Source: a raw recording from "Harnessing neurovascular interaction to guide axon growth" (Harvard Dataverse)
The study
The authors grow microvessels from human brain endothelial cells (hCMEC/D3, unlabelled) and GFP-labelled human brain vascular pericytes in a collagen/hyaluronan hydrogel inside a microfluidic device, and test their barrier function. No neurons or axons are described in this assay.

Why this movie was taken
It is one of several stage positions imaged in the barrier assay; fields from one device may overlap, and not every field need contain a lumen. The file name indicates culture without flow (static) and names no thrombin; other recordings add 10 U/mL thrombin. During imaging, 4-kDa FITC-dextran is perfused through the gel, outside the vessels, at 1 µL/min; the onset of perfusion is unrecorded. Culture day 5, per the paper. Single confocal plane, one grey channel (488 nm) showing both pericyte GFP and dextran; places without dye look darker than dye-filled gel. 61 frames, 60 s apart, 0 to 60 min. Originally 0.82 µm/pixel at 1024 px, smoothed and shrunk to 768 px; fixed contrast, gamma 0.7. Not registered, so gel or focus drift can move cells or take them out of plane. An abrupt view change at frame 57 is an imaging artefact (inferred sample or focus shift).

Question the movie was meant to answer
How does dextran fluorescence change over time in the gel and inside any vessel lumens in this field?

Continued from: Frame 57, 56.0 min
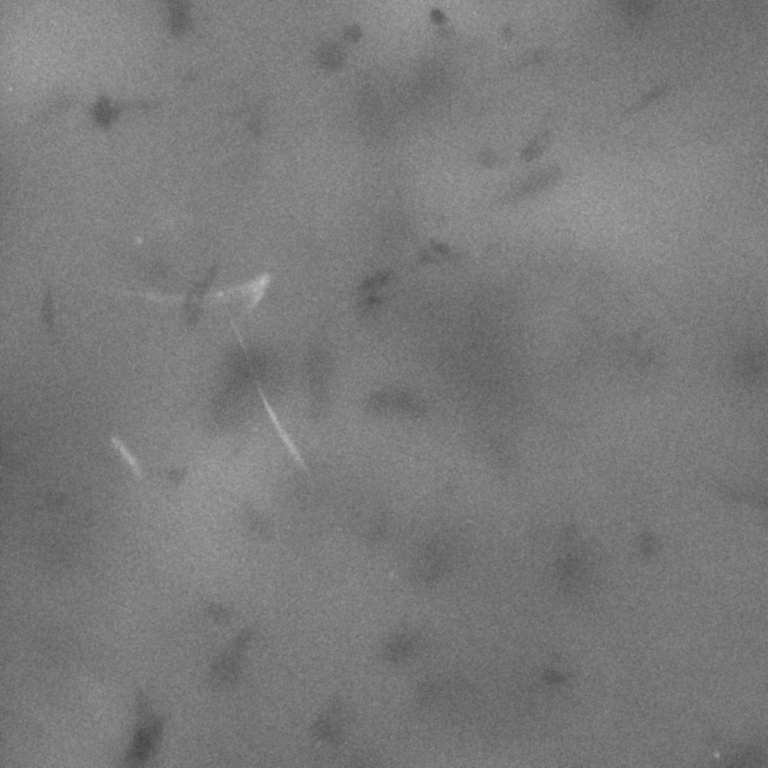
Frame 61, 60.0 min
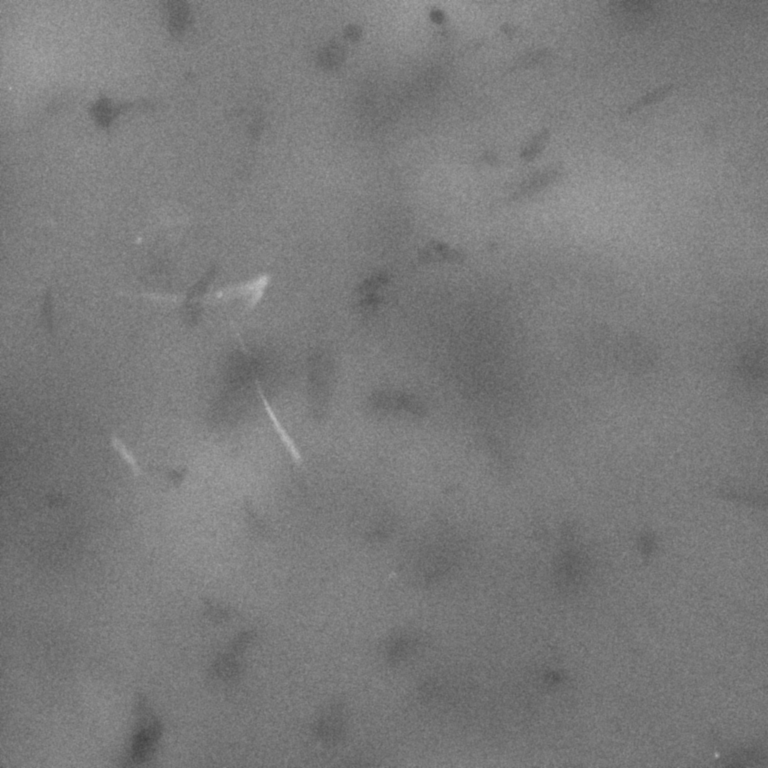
Dextran stays close to balance in the gel at this new depth: extracellular signal barely changes over the last four minutes, with no sign of washout or further loading. Small unlabelled cells keep excluding the dye, and none forms a walled lumen.

The pericyte with the triangular end holds its shape and position, showing no clear migration. The straight GFP-positive process below it dims along its faint upper stretch, and its bright part, about 100 µm long, is at most a few micrometres shorter; the short process at lower left dims slightly. Meanwhile, the dye-excluding band beside the central shadow becomes better defined. These scattered changes fit a plane still settling after the jump better than retraction, although slight shortening of a process cannot be excluded.

Over the hour, dextran filled the gel quickly at first, then ever more slowly until about 45 min, when it levelled off. No sealed lumen was identified at either depth, so this field reports mainly gel loading and cell exclusion, not endothelial barrier strength.

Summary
Human brain endothelial cells and pericytes share a gel whose water-filled pores admit 4-kDa dextran, while intact cell membranes keep it out. A sealed endothelial tube should likewise fill more slowly than the gel. At 0 min the gel held little dye and GFP-positive pericytes stood out, with club-shaped bodies and thin processes. Dextran rose slowly until about 2 min, then quickly, fastest near 4–5 min, with stronger signal on the left. By 9 min it revealed many dye-excluding cells, including a forked cell and a broken arc around a dye-filled space. Loading then slowed but continued at a low rate through 40 min, levelling off only at about 45 min, when supply balanced loss or the gel had equilibrated with the perfusate. The plateau held until 55 min. The main pericyte bodies stayed in place, dye-excluding processes showed no clear outgrowth or retraction, and most slow fading or sharpening fits focus drift. At 56 min the plane jumped to another depth, where dye-filled gel and scattered dye-excluding cells remained stable through 60 min. No vessel was identified at either depth.

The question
The movie answers this partly. For the gel, the answer is clear in direction: dextran signal rises from near black at 0 min, steeply from 2 to 9 min, then more slowly, reaching roughly two-thirds of its final level by 14 min and nearly nine-tenths by 30 min, with a plateau from about 45 to 55 min. Another field of the same device follows a similar course. The fixed display and gamma make these fractions approximate, and the dimmer view from 56 min should not be joined to the curve. For lumens, there is no answer, because none is identified. The space inside the broken arc fills in step with the gel around it throughout: about 47% of its final level at 9 min, 64% at 14 min and 86% at 30 min, against 44–50%, 63–67% and 86–87% in gel outside. It is not a sealed lumen, but gel between cells cannot be told from an open or leaky vessel.

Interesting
1. Some pericytes switch from bright to dark. The upper part of the central GFP-positive cell, the thin curved process at lower left and the pericyte at the arc's lower edge glow at 0 min, but become darker than the gel by about 7, 12 and 30 min. Dye outside probably outshone weak GFP, so some cells the notes called unlabelled may be dim pericytes. Confidence: moderate. Test with a red dextran and CD31 staining.

2. Dye-excluding cells stay dark for nearly an hour, suggesting intact membranes and little dextran uptake. Confidence: fairly high for exclusion, low for uptake, since faint vesicles would be lost in the background. Test with a viability dye, then washout and high-resolution imaging.

3. A single lobed GFP spot near the top separates into two at about 14–18 min, and one part moves away from the other, from about 16 µm apart at 30 min to 38 µm at 54 min, at roughly 1 µm per minute. Its path turns several times while its neighbour stays put, which a straight slanted process crossing a steadily drifting plane would not do. It could be a motile process tip or fragment, or a curved process crossing the plane. Confidence in real movement: low to moderate. Test with registered z-stacks and a membrane marker.

